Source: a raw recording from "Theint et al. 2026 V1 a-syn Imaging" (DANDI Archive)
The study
Lewy body dementias involve alpha-synuclein aggregates in cortical neurons and impaired visual perception. Thy1-jRGECO1a mice received alpha-synuclein pre-formed fibrils, which seed aggregates, or a control solution in primary visual cortex (V1). They were imaged awake through a cranial window over the following months to ask how the pathology affects spontaneous and visually evoked activity.

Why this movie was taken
It is one of many recordings in that comparison, not chosen for its content. Awake head-fixed mouse 408, 5 months after injection; fibril or control is not stated. Two-photon imaging of V1 upper layers, 15 µm deep. Left: jRGECO1a fluorescence, a red calcium indicator that brightens when neurons and their processes fire; it does not report aggregates. Right: same field, dF/F against each pixel's 30th percentile in this clip, black 0% to white +60%; faint flickering grain is photon noise. By protocol, gratings in one of 8 directions drifted for 1 s, with 3 s gray between; onsets and directions are not in the file. The clip covers 0 to 59.6 s, 150 frames, 0.4 s apart, each averaging 4 raw frames (10 Hz), excerpted from 1500. Caption pixel size 1.1 µm. Rigidly aligned and smoothed; depth motion remains, bleaching uncorrected; orientation may be rotated or mirrored.

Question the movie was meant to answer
What calcium activity, if any, occurs in this field during grating presentation, and where and when?

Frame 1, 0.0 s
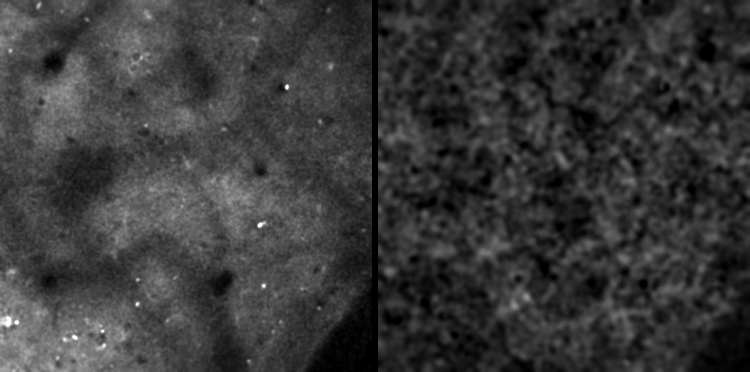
At 15 µm deep, this field lies in layer 1 of V1, where few cell bodies sit and the tissue is mostly neuropil: apical tuft dendrites of pyramidal neurons whose somata lie deeper, and the axons that contact them. Thy1 drives jRGECO1a mainly in pyramidal neurons, so the diffuse glow is probably thousands of their unresolved thin processes. Dark patches and the sharp-edged dark corner are probably vessels or their shadows. The compact bright puncta are probably indicator stored in lysosomes, which jRGECO1a is known to do (PMC4846379, PMC6181368), or lipofuscin; they cannot be read as alpha-synuclein aggregates.

In V1 generally, a drifting grating drives neurons tuned to its direction, while feedback and arousal inputs also reach layer 1. Spikes travelling back into tufts, local dendritic spikes and axonal firing admit calcium, which brightens jRGECO1a within tens of milliseconds. In Thy1-jRGECO1a mice the signal then halves in roughly 110 to 180 ms (PMC6181368), so most of a transient can vanish between two frames. The study asks whether seeded pathology alters such activity, but this mouse's group is unknown.

The network does not start at rest: dF/F averages about 10% and is raised over nearly the whole field, so many processes probably already carry extra calcium. Two adjacent spots in the lower middle and a few short streaks are slightly higher, possibly weakly active dendrites or axons, though one frame cannot separate them from noise.

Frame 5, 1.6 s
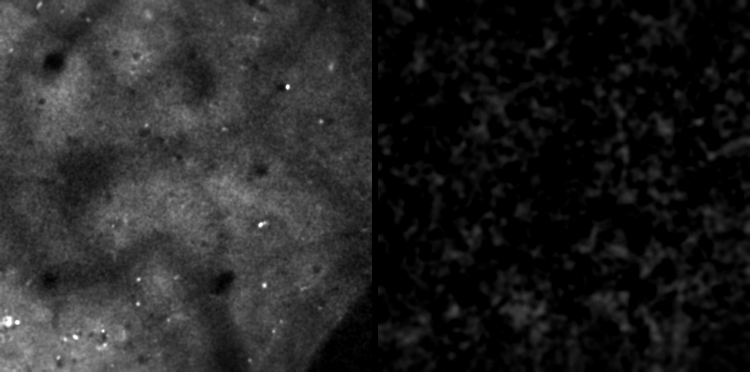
A few small processes fire brief calcium transients while the surrounding neuropil settles. The strongest is a compact spot near the left edge: faint at first, it rises to the top of the dF/F scale at 0.4 s, halves by 0.8 s and is gone by 1.2 s, and weaker spots at the lower left and lower right rise with it at 0.4 s. That fast rise and slower fall fits a short burst of spikes read through jRGECO1a's decay. The left-edge spot brightens in the raw fluorescence with its neighbours unchanged, which argues against tissue movement. It is probably an axonal varicosity or a dendrite crossing the plane.

Meanwhile mean dF/F falls from about 10% at 0.4 s to 2% at 1.6 s across the field. The many fine processes were probably clearing calcium after shared activity, visual or arousal-driven. Without grating times, neither event can yet be called visually evoked.

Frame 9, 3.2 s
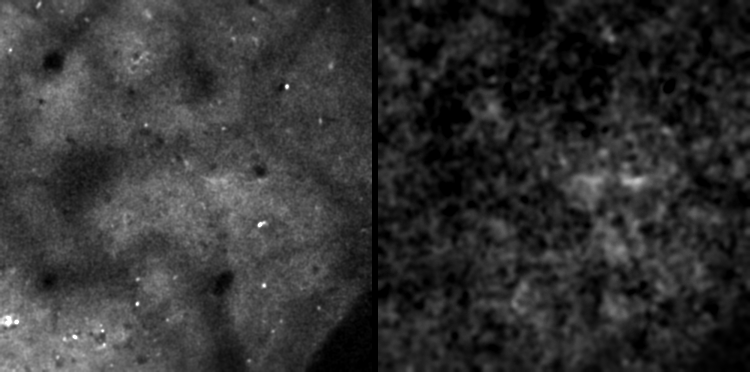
The layer 1 neuropil switches from quiet, isolated firing to a shared rise in calcium. At 2.4 s a short oblique process near the centre brightens in both raw fluorescence and dF/F, then almost vanishes by 2.8 s, as a small burst in one axon or thin dendrite might. A spot in the lower middle stays modestly raised at 2.4 and 2.8 s, perhaps weak local activity.

Between 2.8 and 3.2 s dF/F climbs over most of the field, from about 3 to 8% on average and least toward the top. It is strongest in two short, aligned streaks near the centre and in diffuse patches below them. The streaks could be pieces of one dendrite or axon, or two separate processes, and the patches are probably many unresolved tufts and axons recruited together. A grating response or arousal could do this, but grating timing is unknown. The persistent bright puncta keep their brightness through the rise, so a depth shift or a change in illumination is unlikely to be its main cause.

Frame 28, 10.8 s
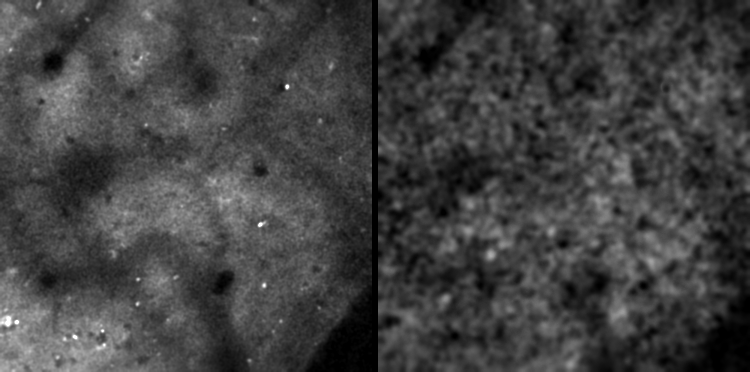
The shared rise sharpens into strong firing in a few processes, collapses, and returns about one grating cycle later. By 4.4 s the central aligned pair nears the top of the dF/F scale, joined by compact spots above it, to its lower left and near the top edge, and several brighten in raw fluorescence too. These are probably varicosities or dendritic segments loaded by bursts. The pair is down to a remnant at 4.8 s, and by 5.6 s the whole field is quiet, as calcium clearance and jRGECO1a decay would leave it.

The neuropil rises again from 7.2 s, and at 8.0 s one member of the central pair saturates dF/F, with both weakly raised at 8.4 s. The same process has therefore been re-engaged 3.6 s after its 4.4 s peak, close to the 4 s grating cycle, though two events cannot show visual drive.

The diffuse signal then reaches about 14% at 8.8 s and stays raised to 10.8 s, while the left-edge process brightens from 8.8 s and again at 10.0 s and the central pair falls back. So long a plateau outlasts a 1 s grating, which suggests sustained arousal-related or other input.

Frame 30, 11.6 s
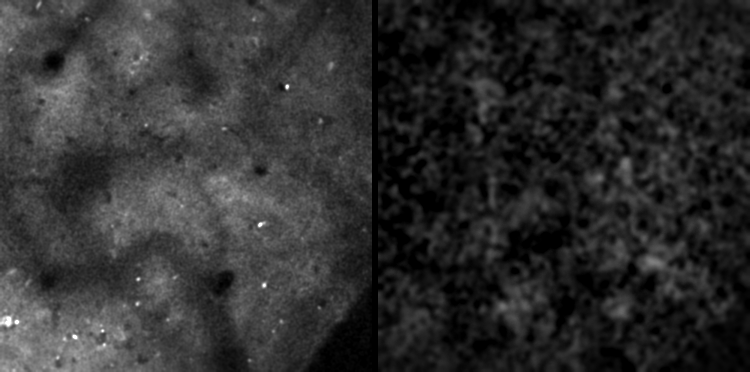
A few layer 1 processes fire a brief, strong burst together, and the broad neuropil signal then falls by about half. At 11.2 s two neighbouring spots at the central site, the aligned pair seen earlier, rise sharply, and the same place brightens in raw fluorescence. Two sites below and to the right join them; both had already been raised on and off over the preceding two seconds. They are probably varicosities or dendritic segments sharing a common input, since connections between them are not visible.

By 11.6 s only weak traces remain at most of these sites, as clearing calcium would leave. A drop this fast needs no movement to explain it, because in Thy1-jRGECO1a neurons the signal halves in roughly 110 to 180 ms (PMC6181368).

The central site has now peaked near 4.4, 8.0 and 11.2 s. The spacing is close to, but slightly shorter than, the 4 s grating cycle, so visual drive remains unproven.

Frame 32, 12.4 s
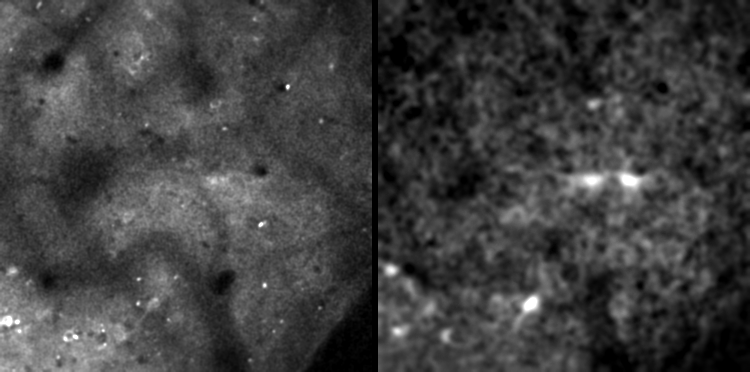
The layer 1 neuropil falls to its quiet floor at 12.0 s, then within 0.4 s a few processes brighten strongly over a widespread rise to about 13% dF/F. Two aligned spots at the central site saturate dF/F, joined by faint signal and matched by a streak in raw fluorescence, so they may belong to one thin dendrite or axon lying in the plane. Below, a compact body with a tapering tail lights up on an oblique process now visible in the raw image, perhaps a small cell or dendritic segment loaded by a burst.

At the lower left, ring-like profiles and spots light up beside the persistent puncta. Ring shapes are what an indicator kept out of the nucleus gives in a small cell body, though a slight plane shift in this frame cannot be excluded.

The central site brightens again only 1.2 s after 11.2 s, so not every event follows one clock. But 12.4 s falls 8.0 s, two grating cycles, after its 4.4 s peak, which makes 11.2 s the odd one out.

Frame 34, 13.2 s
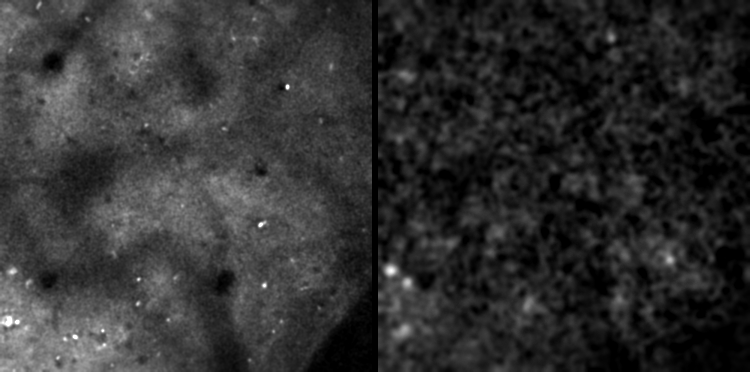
The burst in the central process ends first, and its neighbours and the surrounding neuropil settle one step later. The aligned pair drops from saturation to a faint trace above the neuropil by 12.8 s, and its streak vanishes from the raw fluorescence. Losing about three quarters of the signal in 0.4 s is what jRGECO1a in Thy1 mice allows, with its half-decay of roughly 110 to 180 ms (PMC6181368), so no movement is needed. The compact lower body fades in steps instead, still bright at 12.8 s and clearly raised at 13.2 s, which suggests a larger compartment or continued firing.

The diffuse signal peaks near 14% at 12.8 s and is halved by 13.2 s. At the lower left a second spot peaks at 12.8 s beside the left-edge one, and both stay bright at 13.2 s while the ring-like profile between the puncta fades stepwise. Staggered peaks and graded falls favour separate local calcium events over a shift of the whole plane. A weak spot at the lower right remains, perhaps low-level activity in one process.

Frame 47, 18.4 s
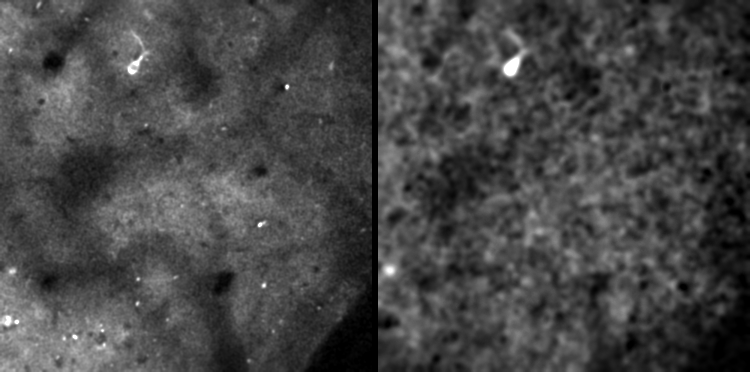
After about 2 s near its lowest dF/F, the layer 1 neuropil re-enters a shared rise, and a small cell-like structure then lights up strongly. One member of the central pair starts to rise at 16.4 s and peaks at 16.8 s, together with compact sites to its lower left and at the lower left, all brighter in raw fluorescence. Its partner barely changes, so the two are at least partly separate compartments. The onset is 4.0 s after 12.4 s, which fits the grating cycle.

The left-edge process brightens at 17.2 s, before the neuropil climbs, and stays high to 18.4 s, so it fires on its own schedule. By 18.4 s a teardrop-shaped body near the top saturates dF/F, with a curved process rising from it. The raw image shows a bright rim around a dimmer core about 12 µm across, at the place where a faint ring of puncta sat before. jRGECO1a normally stays out of the nucleus (PMC4846379), so this is probably a small neuron whose resting rim was already in the plane; a swollen dendrite is possible. A slight plane shift in this frame may add to the signal but cannot explain most of it.

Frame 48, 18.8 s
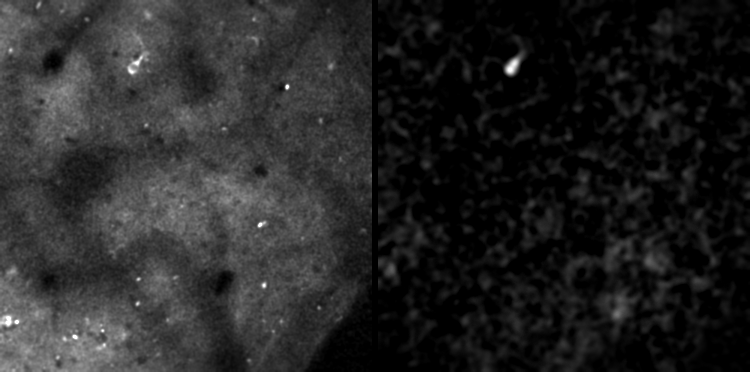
The layer 1 neuropil drops back toward its quiet level while the teardrop-shaped body stays strongly raised. Mean dF/F falls from about 15 to 2.5% within 0.4 s, leaving weak patches at the lower right. That is fast, but within the reach of jRGECO1a in Thy1 mice, where the signal halves in roughly 110 to 180 ms (PMC6181368). The body remains near the top of the scale but no longer saturates throughout, and its curved process fades much more. A larger compartment usually clears calcium more slowly than a thin process, so this order fits the tail of a burst in one small neuron or swollen dendrite.

A small plane shift may contribute, since persistent puncta sharpen slightly as the process fades. It is a weaker explanation than firing, because the body's rim, dimmer core and neck keep their shape and place while only their brightness changes. The left-edge spot fades at the same time, as it would if it had shared the burst.

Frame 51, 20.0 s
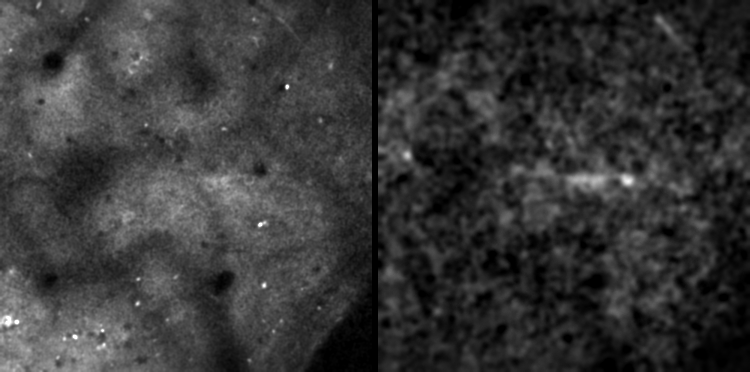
The teardrop-shaped body finishes its transient while the neuropil stays fairly quiet, then a new shared rise recruits a few processes. Its dF/F drops steeply by 19.2 s, leaves a trace at 19.6 s and sinks into the rising neuropil by 20.0 s. This graded tail favours calcium clearance after a burst. The raw image keeps a dim ring with a dark core and short neck at the same place, which supports a small cell body at rest.

Between 19.6 and 20.0 s much of the neuropil brightens. At the central site the aligned pair returns as a streak and compact spot, and a thin, straight process near the top right appears in both raw fluorescence and dF/F, probably an axon or fine dendrite. Simultaneous onset suggests common input, although brief movement during scanning could stretch the central streak. The central site has now peaked near 4.4, 8.0, 12.4, 16.8 and 20.0 s, on average 3.9 s apart. That spacing makes grating drive at this site likely, even though 11.2 s falls off the pattern and onset times are unknown.

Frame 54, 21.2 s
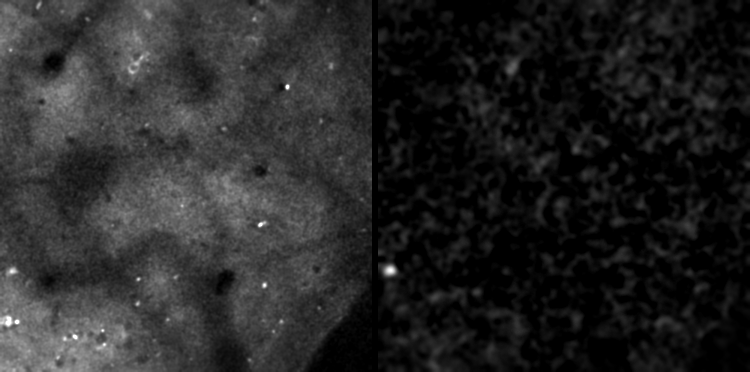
The layer 1 processes peak one after another instead of together. The central streak and its aligned spot fade to weak traces by 20.4 s, and the thin process near the top right is lost, while the neuropil stays raised. The teardrop-shaped body brightens again at 20.4 s and peaks at 20.8 s, as a fainter spot below it and the left-edge spot rise. In raw fluorescence its rim and neck light up around the same dim core, so this is probably renewed firing of the same small neuron. The order suggests separate bursts within one shared episode, not a single simultaneous response.

Between 20.8 and 21.2 s the neuropil collapses and the body drops to a trace. A fall of this size in 0.4 s fits jRGECO1a's half-decay of roughly 110 to 180 ms in Thy1 mice (PMC6181368), and the persistent puncta hold steady, so depth motion is not required. The left-edge spot stays bright against quiet neuropil, so firing there continues after the rest has stopped.

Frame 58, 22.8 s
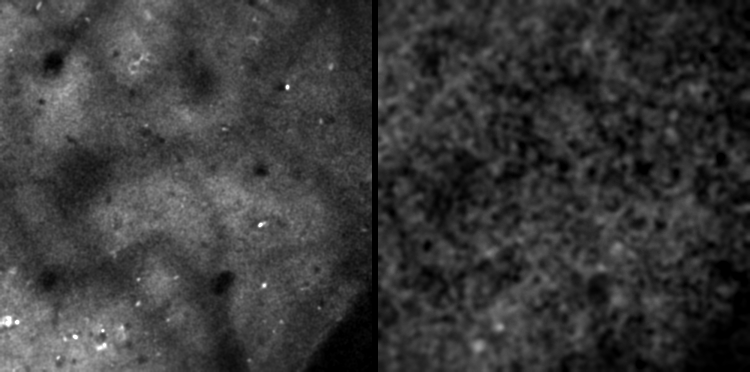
The left-edge process clears its calcium on its own, and then the layer 1 neuropil begins another shared rise. The left-edge spot falls from near saturation at 21.2 s to a clear remnant at 21.6 s and a faint trace at 22.0 s, while the neuropil stays close to its floor. This graded fade, matched by dimming in raw fluorescence, fits the end of a burst in a varicosity or dendritic segment, with the neuropil too quiet for a change of the whole plane to explain it.

Weak patches in the centre and lower right at 22.0 s precede a mild spread at 22.4 s, when the teardrop-shaped body is faintly raised, and a near field-wide rise to about 10% by 22.8 s. Two small spots low in the field stand out only modestly, so many unresolved processes were probably recruited weakly. This rise comes about 2.4 s after the one at 20.4 s, off the 4 s grating cycle, so arousal or other ongoing input is at least as likely as a grating.

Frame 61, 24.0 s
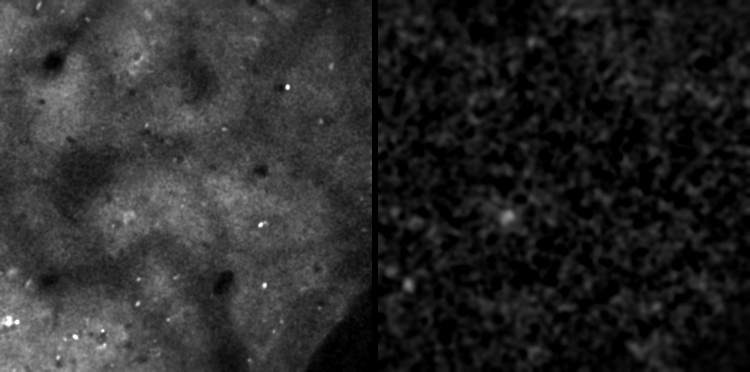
The layer 1 neuropil slowly clears its shared rise while a few structures stay active, peaking in turn. At 23.2 s the teardrop-shaped body flares to near the top of the dF/F scale, and in raw fluorescence its rim, neck and curved process all brighten around the dim core. It falls steeply by 23.6 s and is almost gone by 24.0 s. That the whole outline lights up once more supports one small neuron over a cluster of separate processes.

Two central spots rise at 23.6 s; one, a ring-like profile also bright at 16.8 s, persists at 24.0 s against nearly quiet neuropil, so ongoing local calcium entry is likely. At the left edge, one spot leads at 23.2 s and a neighbour peaks at 23.6 s, then fades, probably separate varicosities or segments. A thin process near the dark corner shows only at 23.6 s.

The staggered timing does not point to a single grating-locked response in this second.

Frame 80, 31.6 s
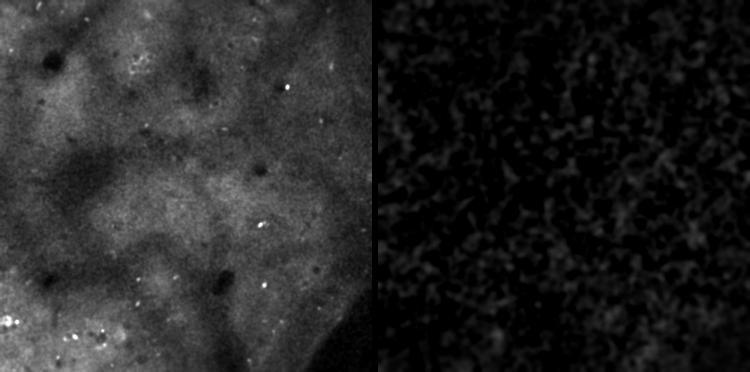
Single processes fire first, and the layer 1 neuropil then spends most of this interval quiet, broken by two moderate shared rises. At 24.4 s the ring-like profile left of the central pair peaks against quiet surroundings, then fades by 25.2 s. The neuropil rises to about 8% at 25.2 s, when an elongated patch appears at the central site; one member of the pair sharpens there at 25.6 s, in raw fluorescence too, as the neuropil falls. By 26.0 s nearly the whole field is at its floor, so many processes had probably cleared their calcium, though a slight shift of the tissue around 26 to 28 s may add to so uniform a drop.

The neuropil stays near baseline until 30.0 s. The left-edge spot starts to rise at 29.6 s, is clear at 30.0 s against an almost black field, and peaks at 30.4 s with a field-wide rise and two compact sites right of centre, one of them the other member of the central pair. All are gone by 31.6 s. The teardrop-shaped body stays quiet.

The 24.4 s event falls one 4 s cycle after 20.4 s, but little happens at 28.4 s and the 30.4 s rise is off the pattern, so any grating response here is intermittent.

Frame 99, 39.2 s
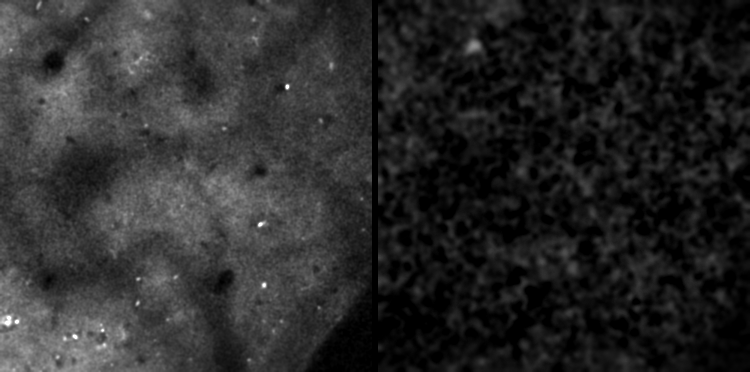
Single layer 1 structures now fire strongly without a matching rise in the surrounding neuropil. At 32.4 s the teardrop-shaped body saturates dF/F again with its upward process and stays there at 32.8 s, while the neuropil is only mildly raised and the raw-image puncta hold steady. This favours a real burst over depth motion. Its rim, neck and process light up together around a dim core, so a small neuron fits best; a swollen dendrite is possible. It is down to a trace by 33.6 s. A separate spot near the top edge peaks with it at 32.8 s, fades, and brightens again at 34.0 s.

The neuropil then rises to about 9% at 35.6 s, most toward the lower right, and falls to its floor by 36.8 s. Calcium clearance probably explains most of this, though a small lateral jump near 36.0 s may contribute. Another compact site, up and to the left of the teardrop, is raised from 35.2 to 36.0 s, goes dark, then flares at 38.0 s and again at 38.8 s against an almost silent field, and is fading at 39.2 s. It is probably a small cell body or a dendrite in cross-section firing repeated bursts. The 32.4 s onset fits the 4 s pattern of earlier central events; the 38.0 s burst does not.

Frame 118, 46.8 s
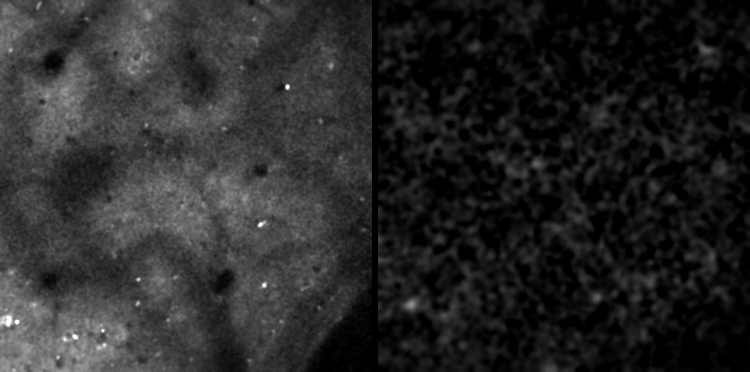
Brief bursts now appear at scattered layer 1 sites, mostly at different times, with one moderate shared rise of the neuropil. The site up and to the left of the teardrop has cleared by 39.6 s. At 40.4 s one member of the central pair, beside a small dark patch, flares alone while its partner barely changes, and the neuropil then climbs to about 9% across the field by 41.2 s. The spot is gone by 41.6 s and the field is quiet by 42.0 s, as a short burst and calcium clearance would leave them.

The neuropil at the lower right is raised at 43.2 s, while a round lower-left structure begins to brighten. It peaks at 44.4 s, clearly in raw fluorescence too, joined by a short streak and a central spot that outlasts it. Most puncta hold steady, so local calcium entry is likely there.

By 45.6 s almost the whole field is at its floor. At 46.8 s the neuropil partly recovers, with a compact spot near the left edge. The teardrop-shaped body stays quiet. The bursts at 40.4 and 44.4 s are exactly 4.0 s apart and fall on the same beat as the central events at 12.4 and 20.4 s, so different processes may be answering successive gratings.

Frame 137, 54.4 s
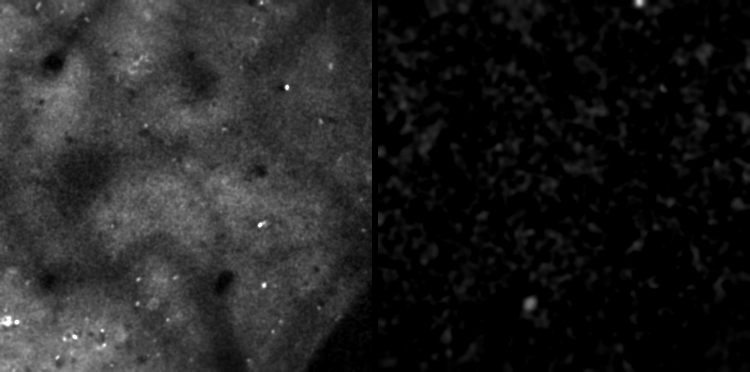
The layer 1 neuropil makes several small, brief shared rises, and a few compact structures brighten almost alone. The largest rise, about 8%, comes at 48.4 s with a small spot at the top right. A weaker one at 49.2 s is strongest in an elongated patch beside the lower-left puncta, brighter in raw fluorescence too, so a local group of dendrites or axons was probably recruited more strongly. Further rises of 4 to 5% follow at 51.6 and 53.6 s.

At 52.4 s the round lower-left structure flares again against quiet neuropil, filling a disc about 13 µm across in the raw image, so it is probably a small cell body or thick dendrite. A top-edge spot is bright from 53.6 to 54.4 s, and at 54.4 s a round spot in the lower middle joins it, with a faint ring in raw fluorescence. These are probably bursts in separate compartments, though an edge site is vulnerable to alignment shifts.

The teardrop-shaped body stays near rest, its ring only dimmer, which fits slow depth drift over the minute. The 48.4 and 52.4 s events continue the 4 s beat seen at 40.4 and 44.4 s; the 54.4 s spots do not.

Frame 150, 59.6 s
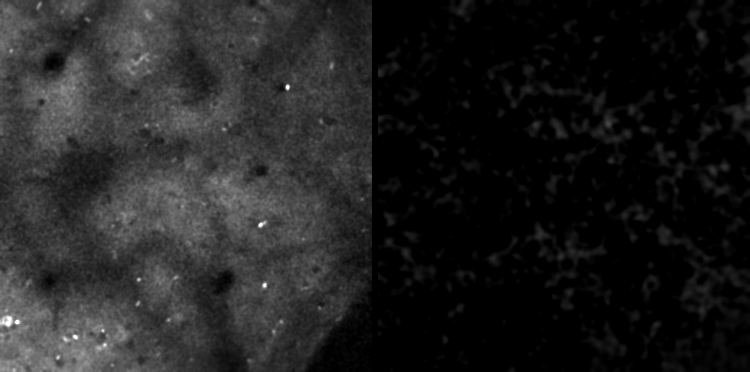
The layer 1 neuropil makes one last shared rise, recruits a few stronger sites, and ends the clip quiet. The lower-middle spot peaks at 54.8 s and, like the top-edge one, has faded by 55.2 s. The neuropil climbs to about 7% at 56.4 s, when both members of the central pair brighten together again and the lower-middle site fires strongly. At 56.8 s a central site, the left edge and a spot near the top, also brighter in raw fluorescence, peak as the pair fades. Nearly all have cleared by 57.2 s. A small spot above the centre shows briefly at 59.2 s, and weak patches at 59.6 s are little above noise.

The late quiet is probably real: resting fluorescence fell only about 3 to 4% over the clip, while strong local transients became far rarer, so bleaching explains little of it.

The 56.4 s rise falls on the same beat as earlier events. Across the clip, strong local transients cluster 0.4 to 0.8 s after each multiple of 4 s, with nearly half of them in that fifth of the cycle. Activity is sparse and many events are off the beat, but part of it follows the grating cycle.

